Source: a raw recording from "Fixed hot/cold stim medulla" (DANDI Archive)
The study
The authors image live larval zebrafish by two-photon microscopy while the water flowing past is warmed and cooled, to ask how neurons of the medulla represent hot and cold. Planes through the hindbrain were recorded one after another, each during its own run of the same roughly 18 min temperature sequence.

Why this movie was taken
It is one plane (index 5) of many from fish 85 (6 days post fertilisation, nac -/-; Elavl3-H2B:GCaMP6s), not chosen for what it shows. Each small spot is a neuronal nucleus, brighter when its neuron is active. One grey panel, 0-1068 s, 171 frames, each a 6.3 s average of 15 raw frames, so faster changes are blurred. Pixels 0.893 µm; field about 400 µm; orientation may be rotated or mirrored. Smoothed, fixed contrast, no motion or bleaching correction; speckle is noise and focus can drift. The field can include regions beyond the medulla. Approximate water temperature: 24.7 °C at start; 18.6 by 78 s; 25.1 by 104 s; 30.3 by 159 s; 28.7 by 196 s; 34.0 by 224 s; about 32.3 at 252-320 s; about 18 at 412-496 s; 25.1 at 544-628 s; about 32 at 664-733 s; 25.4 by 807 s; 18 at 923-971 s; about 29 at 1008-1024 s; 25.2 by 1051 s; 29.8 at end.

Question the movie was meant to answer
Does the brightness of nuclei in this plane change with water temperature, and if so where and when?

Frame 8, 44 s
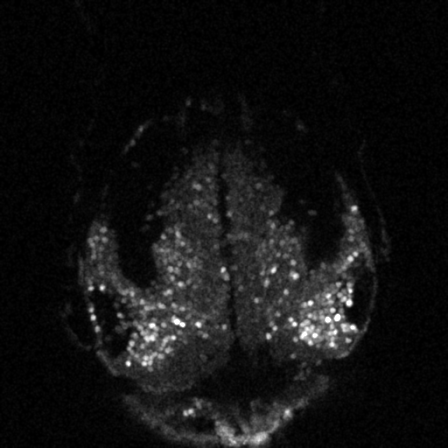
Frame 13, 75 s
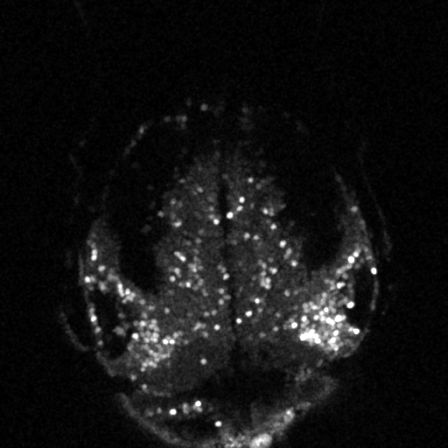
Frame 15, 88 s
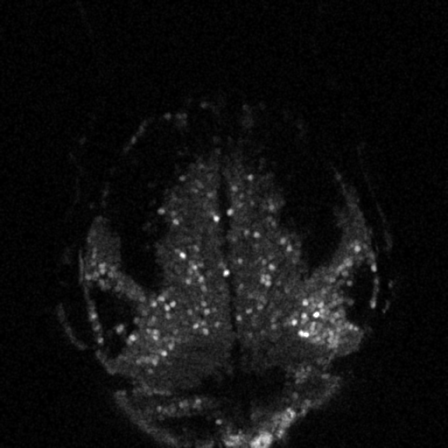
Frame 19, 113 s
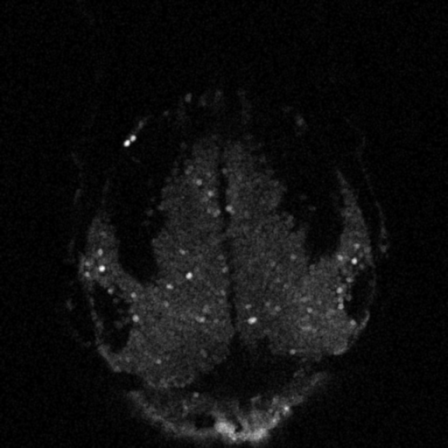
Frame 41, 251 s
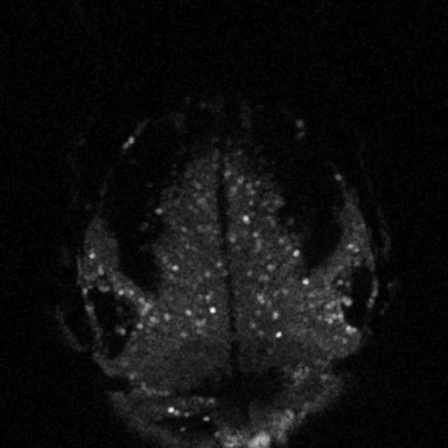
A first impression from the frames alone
The territory that surges on warming also bursts briefly during cooling and at near-steady temperature. Frames: the medial bands lit at 44 s, during cooling, overlap the territory of the mirrored clusters at 635, 653 and 999 s, during warming. A weaker diffuse brightening of medial tissue appears at 854 s, when water is near 24-25 °C, and another at 974 s as the cold hold ends. Each is transient while the lateral cores follow their own course. Inference: this may be one shared motor or arousal network that different thermal changes can trigger, so calling it a warming population may be wrong. The notes describe these bursts separately.

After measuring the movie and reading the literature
Hindbrain cells flare on warming and without it
In one larval zebrafish, the strip of hindbrain that flares on warming also flares at steady temperature, sometimes with the same nerve cells, and during cooling, where reuse of the warming cells was not established.

Two limits come first. No tail signal accompanies the files, so motor or arousal cause is untested; and reuse of cooling-burst nuclei on warming was tested and not established (0 of 16 pairs).

The reader noticed that medial hindbrain tissue which surges on warming also flares at other times, and proposed one motor or arousal network. The flares are real: brief bilateral transients at 44 s (cooling), 163 s, 270-276 s (steady 32 °C), 635 s, 974 s and 999-1005 s, with a weak one at 854 s. At 44, 854 and 999 s outside tissue changes by 0 to 11% while the medial bands brighten by 24% to 141%; the 974 s event is less clean. The territory is only partly shared: 44 s resembles 854 s (0.80) far more than 999 s (0.31).

Cell identity narrows the claim further. The 44 s and 854 s flares share 17-19 of the 32 strongest nuclei (6.6 expected). The 854 s and 999 s flares share moderately (13 of 32). The 44 s and 999 s flares do not pass (9 of 32), nor do 974 s and 999 s (4 of 32). Over six movies, cooling and warming bursts exceed the quiet bound in 4 of 16 pairs and pass the nucleus test in none. Steady or slowly drifting bursts fare better in fish 85: 20 of 48 pairs by correlation, 9 of 48 by nuclei, mostly at hot steady temperature. These pairs are not independent.

At steady 25.1 °C, three other planes of this fish burst at different times, 565, 590 and 609 s. Only plane 4's burst clearly reuses warming nuclei (2 of 4 warming bursts; 10-11 of 22 nuclei, 4.6 expected). Plane 8's matches one of four by correlation and none by nuclei; plane 15's matches none. The 999-1005 s burst recurs in 4 of 4 planes but in neither other fish.

The best reading, an inference (about 60%), is several partly overlapping ensembles related to movement or arousal. Separate ensembles that merely share territory remain a serious rival (25%). Averaging 15 raw frames could merge two movements and so create or dilute partial overlap, and focus shifts with temperature probably hide some sharing; neither readily makes the same sparse nuclei recur minutes apart.

The record does not mention this and I found no source paper. The nearest opened work, PMC10310322, already reports behaviour-driven hindbrain and medial swim-start neurons with tail recording under heat. What remains new is the burst-by-burst comparison of nuclei in one fish: a caution against calling every medial warming surge thermosensory.

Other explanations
1) One network triggered by every change (the reader's strong form). For: overlapping broad maps, 8 vs 138 0.80. Against: 0 of 16 cooling x warming pairs by nuclei; 8 vs 27 0.11, 156 vs 160 0.07 against a 0.58 ceiling. 5%.
2) Separate ensembles, including thermosensory ones, that only share territory. For: those same failures; plane 15 (2 of 15 cooling or steady x warming pairs by correlation, 0 of 15 by nuclei); the 999-1005 s burst in 4 of 4 planes (chance about 7e-5 for that window, chosen after the fact). Against: the 25.1 °C burst in plane 4 shares 10-11 of 22 strongest nuclei with two warming bursts (4.6 expected), and main 302 s vs 163 s shares 19 of 31 (6.3 expected). 25%.
3) Movement or focus artefact. For: temperature-linked drift of 2-5 px, shift at frame 160, no raw frames. Against: stable outside tissue in most events, sparse bilateral nuclei, decay over 1-2 frames. About 5% for the bursts; quite likely to have lowered some overlaps.
4) Bright or responsive nuclei simply co-vary. For: fish 92's 0.40 (cooling vs warming) falls to 0.17 after removing baseline and SD, with 2 of 20 nuclei shared. Against: plane 4's 0.51-0.52 stays 0.41. About 5% overall.

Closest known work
Nearest: PMC10310322 (passages opened; MINE, eLife 2023, H2B:GCaMP6s larvae, random heat, tail recorded): behaviour-driven neurons enriched in hindbrain, swim-start neurons in medial hindbrain, mixed temperature-behaviour neurons. Same: medial hindbrain cells tied to behaviour during temperature stimuli. Left as new: only the comparison of which nuclei take part in cooling, warming and steady-temperature bursts, not seen in the passages read.
PMC12151342 (passages opened): mixed-selectivity neurons and swim initiation; behaviour and models.
PMC6134141 (passages opened): medial glycinergic stripe active at swim onset; visual stimulus.
PMC12393609 (passages opened): motor-associated hindbrain neurons; different question.
PMC4841782 (abstract opening only): spontaneous turning-related hindbrain populations.

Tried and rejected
My first summary put cooling, warming and steady bursts in partly the same cells; the full pair count removed cooling x warming from that claim. Other counter-results: plane 8's 590 s burst matches 1 of 4 warming bursts by correlation (0.32) but only 4 of 19 nuclei (3.9 expected); plane 15's 609 s burst matches 0 of 3; fish 62 0 of 4 pairs; in plane 4 the 1068 s warming burst correlates 0.50 with the sustained cold pattern, so it is contaminated. Early Spearman on 106 picked nuclei was noisier. Shared baselines inflated the ceiling and were separated. AVERAGING: 15-frame averaging can merge two movements into one frame and so create or dilute partial overlap, such as the 44 - 854 - 999 s chain; rapid motion within a frame could not be tested. It does not by itself explain the same sparse nuclei in bursts minutes apart. Three late searches found no direct match.

